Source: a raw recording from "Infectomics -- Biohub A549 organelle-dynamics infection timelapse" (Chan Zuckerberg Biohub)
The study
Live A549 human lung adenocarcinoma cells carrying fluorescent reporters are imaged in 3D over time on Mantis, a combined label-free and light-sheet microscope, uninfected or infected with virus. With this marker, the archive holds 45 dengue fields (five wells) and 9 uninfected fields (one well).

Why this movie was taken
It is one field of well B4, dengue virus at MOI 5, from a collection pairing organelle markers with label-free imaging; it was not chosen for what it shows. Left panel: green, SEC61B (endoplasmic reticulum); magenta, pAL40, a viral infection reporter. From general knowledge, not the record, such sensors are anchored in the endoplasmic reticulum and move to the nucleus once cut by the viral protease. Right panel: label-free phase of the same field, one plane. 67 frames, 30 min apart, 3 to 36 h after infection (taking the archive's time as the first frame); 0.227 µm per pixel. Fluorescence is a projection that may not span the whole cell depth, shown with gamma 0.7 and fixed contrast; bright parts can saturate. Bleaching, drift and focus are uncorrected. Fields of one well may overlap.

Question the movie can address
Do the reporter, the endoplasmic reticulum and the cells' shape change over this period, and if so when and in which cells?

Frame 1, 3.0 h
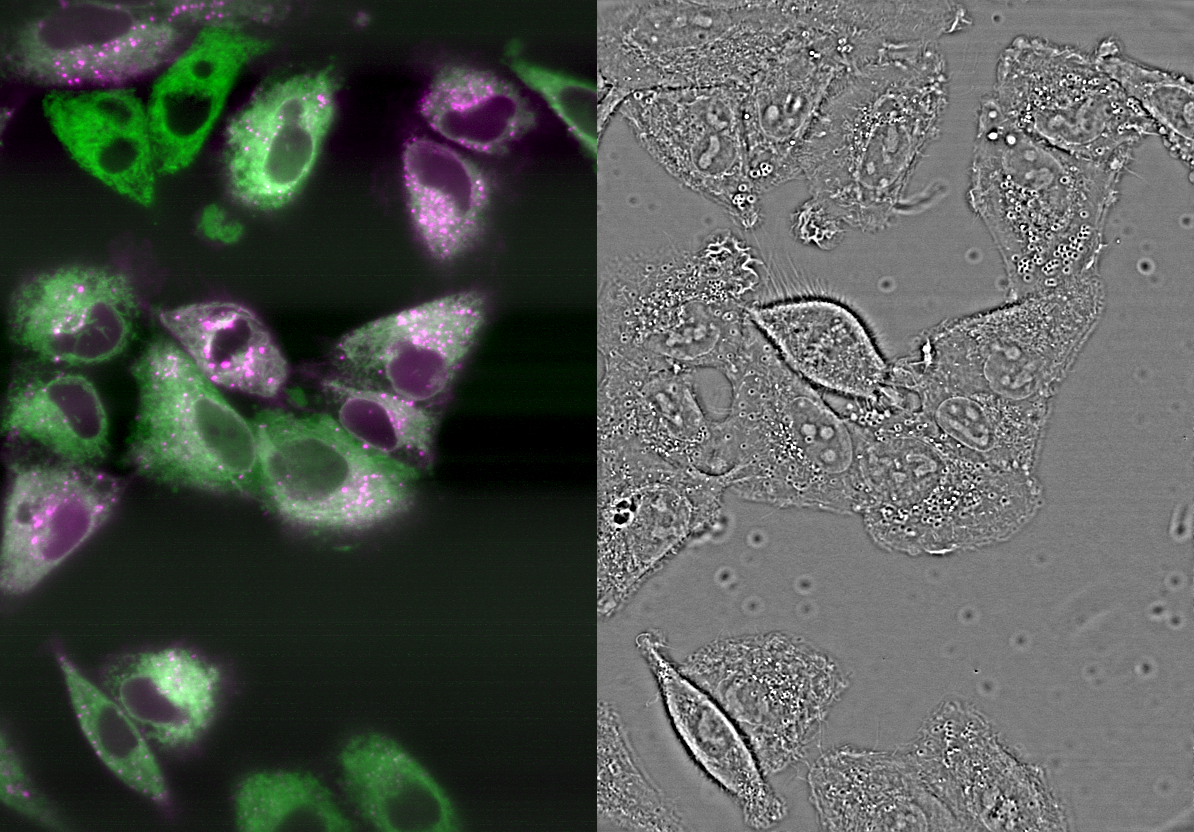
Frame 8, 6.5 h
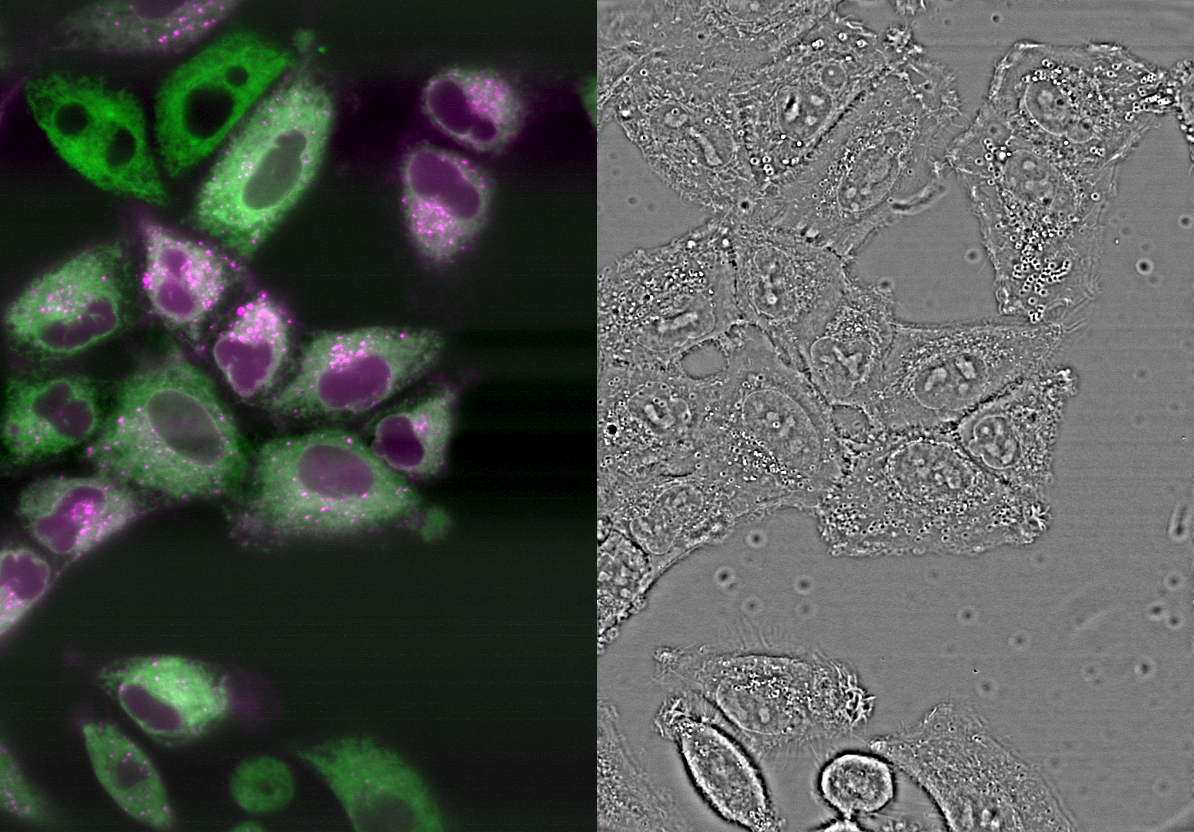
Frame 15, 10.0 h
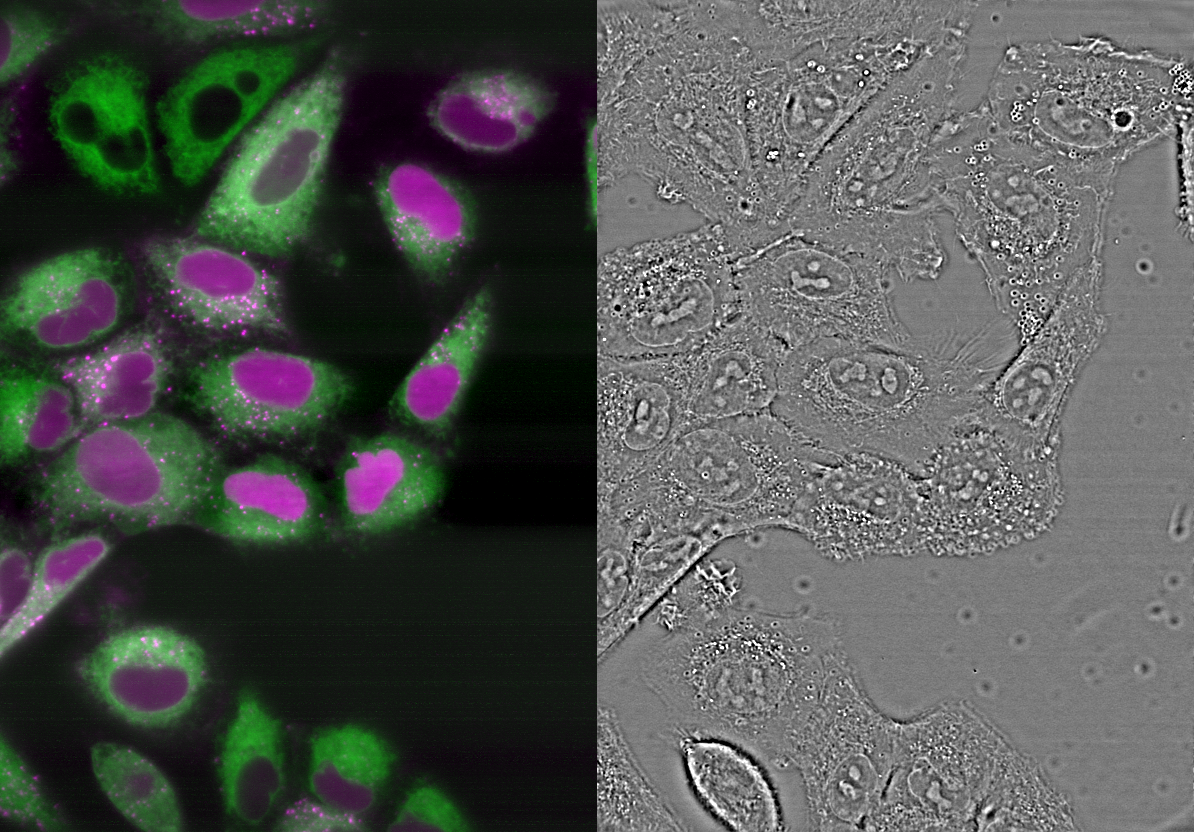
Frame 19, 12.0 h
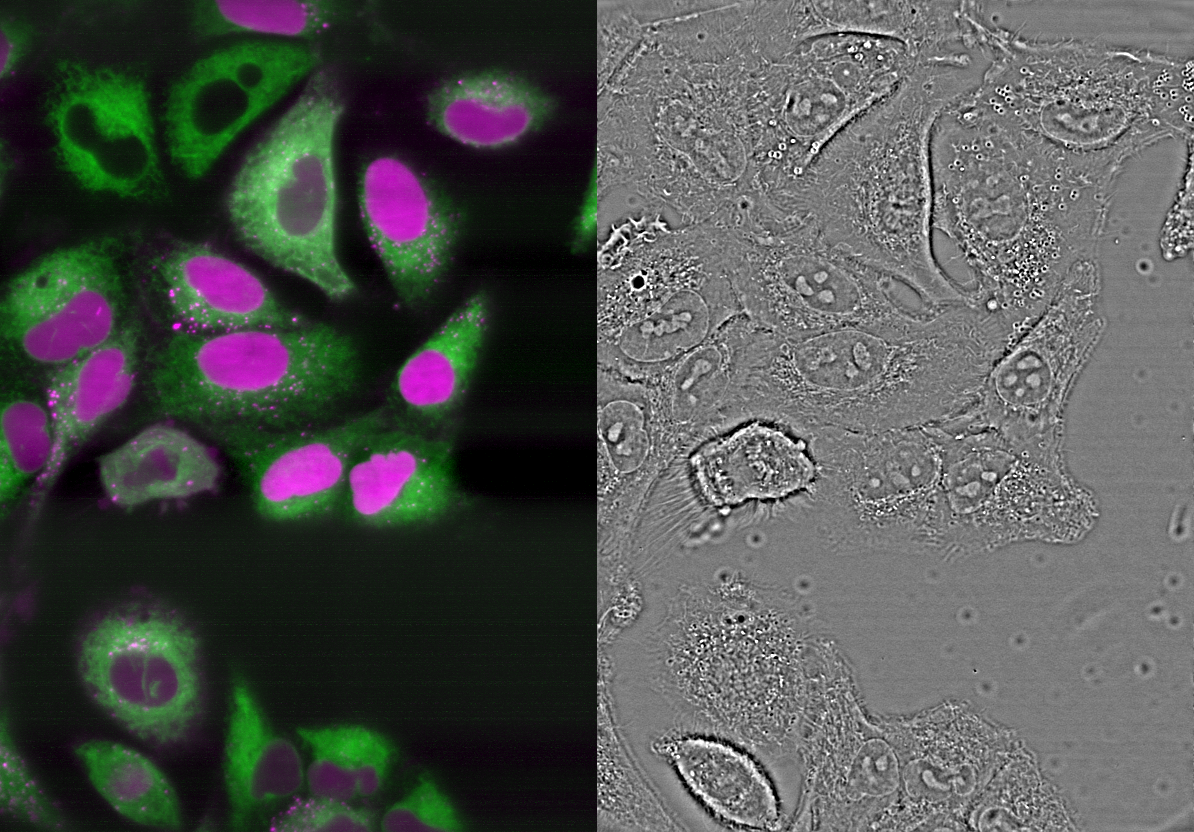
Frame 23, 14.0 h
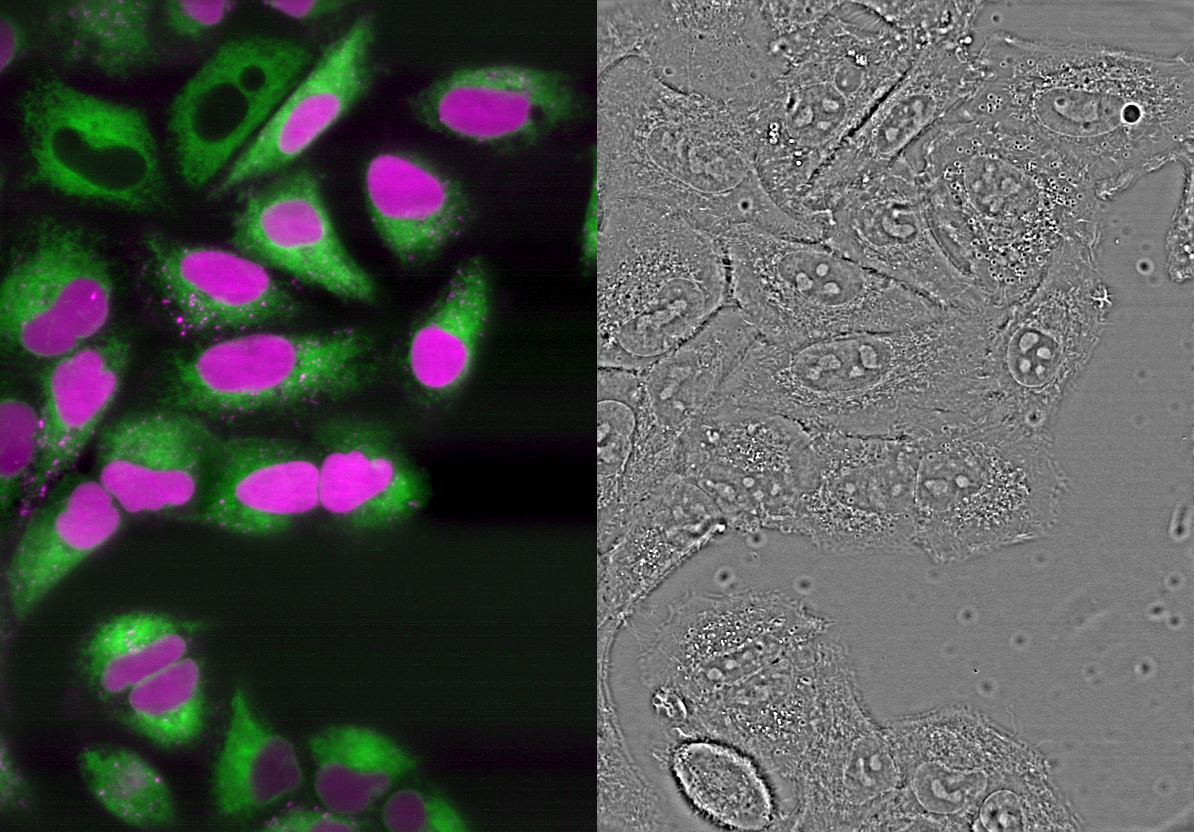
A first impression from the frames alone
Mitotic cells act as a built-in solubility test: pAL40 stays with the ER early and spreads beyond it later. Seen: at 3.0 h pAL40 lies in puncta and an ER-like band around a dark zone, and at 7.5 h the rounded cell shows reporter overlapping SEC61B. At 12.0 h a pAL40 fringe extends past the ER. At 18.5, 23.5 and 31.0 h pAL40 reaches the cell edge and fills SEC61B-poor areas. Established: nuclear envelope breakdown mixes soluble nuclear proteins with the cytoplasm, while membrane-anchored proteins stay with the ER. Inference: each mitosis shows the free fraction of reporter, so the sequence tracks a change from bound to soluble pool independently of nuclear import. It also bears on whether daughters of the 7.5 h mitosis gained their nuclear signal by later cleavage rather than by trapping.

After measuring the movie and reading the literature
Dividing infected cells reveal reporter freed from ER
In all 8 late-dividing dengue-infected cells measured, the infection reporter spilled through the whole cell when the nuclear wall dissolved, while it still followed the endoplasmic reticulum (an internal membrane network) in 7 of 7 early divisions and in all 15 uninfected ones; this is what one expects of a reporter already set free and held in the nucleus.

Untested first: no uncleavable reporter or protease inhibitor was filmed, so what frees the reporter is inferred.

A protein held on the endoplasmic reticulum (ER) should stay with it when the nuclear envelope breaks down in mitosis; a soluble nuclear protein should flood the cell. The first reader proposed that successive mitoses show the dengue reporter pAL40 passing from one state to the other.

The picture is real. Early dividing infected cells carry the reporter in puncta and in a pattern matching SEC61B. At 18-31 h it fills the cell to its edge, including SEC61B-poor regions. On an index where 0 means the reporter follows the ER and about 1 means it ignores it, 7 of 7 infected cells before 10.5 h score at most 0.46, 8 of 8 from 15.5 h score at least 0.72, and 15 of 15 uninfected cells score at most 0.42. Well A4 repeats the shift; B3 is consistent but not significant (5 cells). Uninfected cells come from one well. Cells were picked by eye.

Could the projection produce this? Simulated soluble and ER-bound pools inside the real outlines read 0.84-1.06 and 0 in the late cells, so projection alone is unlikely to. The index is noisy, however: uninfected cells run from -0.47 to 0.42, and one 12.5 h round cell cannot be scored usefully.

The expected cause of the spill is a reporter already free in the nucleus. All 8 cells with a clearly nuclear reporter beforehand spread it, and 7 of 7 without did not (rho 0.83). Time and nuclear load rise together and cannot be separated with 15 cells (partial correlations 0.40 and 0.48). The mitotic test therefore adds little to what interphase nuclei already show.

One case goes against a tidy account. The 7.5 h cell scores -0.08, although its nucleus seemed to hold a pool of 271-397 units against 1142 in the mitotic cell, which should have been visible. Blur correction or scatter may explain it. Its daughters rise from 848 to 2158 units between 8.0 and 9.5 h, so most of their signal came later, as the reader suspected; this is one mitosis.

Lower SEC61B at the rim of late infected mitoses did not survive stage matching (telophase p 0.14), and I make no claim of it.

The archive has no paper. The nearest opened, FlavER (PMC9640912), describes an ER-anchored dengue sensor released to the nucleus from about 8 h, with none in mock. What remains new is only the view in dividing cells: a sound internal check whose biology is expected.

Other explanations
1. Mitosis alone spreads or blurs the reporter: 0 of 15 uninfected cells do so; about 3%.
2. Projection, background, saturation or bleed-through: linearised, unsaturated, nine settings, reporter becomes anticorrelated with green; simulated dome-shaped soluble pools in the real outlines read 0.84-1.06 in late cells, as observed (0.72-1.32), and ER-bound ones read 0. About 4%.
3. ER leaving the cortex rather than reporter leaving the ER: rim SEC61B is lower in late dengue mitoses overall (0.54 against 0.74, p 0.003), but this does not hold when stage is matched (telophase p 0.14; one metaphase; no uninfected prometaphase). Unproven; about 3% as main cause.
4. New soluble reporter or host cleavage in infected cells instead of viral protease: not excluded; about 10-15%, a rival to the cause only.
5. Time since infection rather than each cell's nuclear load as predictor: not separable here (partial 0.40 against 0.48).

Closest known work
Nearest, opened (passages): PMC9640912, FlavER, an ER-anchored reporter with an SV40 NLS cut by NS2B3 in dengue-infected U2OS cells; nuclear signal from about 8 h, rising steadily, none in mock; inactive protease does not release it. Same: sensor logic, timing, negative mock. Differs: cell line, possibly construct; word searches for mitosis, daughter, dividing found no mitotic readout. Left as new: only that dividing cells show the released share directly.
PMC7600424 (opened, passages): same idea for coxsackievirus B, with peripheral ER loss; no mitotic readout found.
PMC11203561 (opened, passages): ER-to-nucleus sensor for SARS-CoV-2 PLpro; division mentioned only for plasmid entry.
PMC10127671 (abstract only): hepatitis B core moves from nucleus to cytoplasm through cell division; same principle, different virus and protein.
PMC8129912 (abstract only): review of nuclear envelope remodelling in mitosis.
PMC10754076 (abstract only): flavivirus gathers ER near the nucleus; bears on rival 3.

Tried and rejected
Withdrawn after testing: (a) my claim that the index is blind in the 7.5 h cell, since simulation shows it should see a 30% pool; (b) per-cell state beats clock time, not separable; (c) ER withdrawal from the rim, not significant when stage-matched.
Corrected points: the 29.5 h frame used as pre-mitotic for the 30.0 h cell was already mitotic; the frame before gives a nuclear/cytoplasmic ratio of 39 instead of 1.7 and rho falls from 0.90 to 0.83. Two B3 daughter points missed the nuclei; repositioned they read 0.445 and 0.369.
The phase-halo detector gave about 200 hits per movie, mostly ruffles and dying cells, so mitoses were picked by eye, not blind and not a full census. A check returned nothing and was rerun as a check. Exact mass balance rejected: projection depth unknown and early nuclei segment unstably (area 2991 to 4734 in one step). Two dengue wells (A3, B2) and two uninfected fields were not opened.

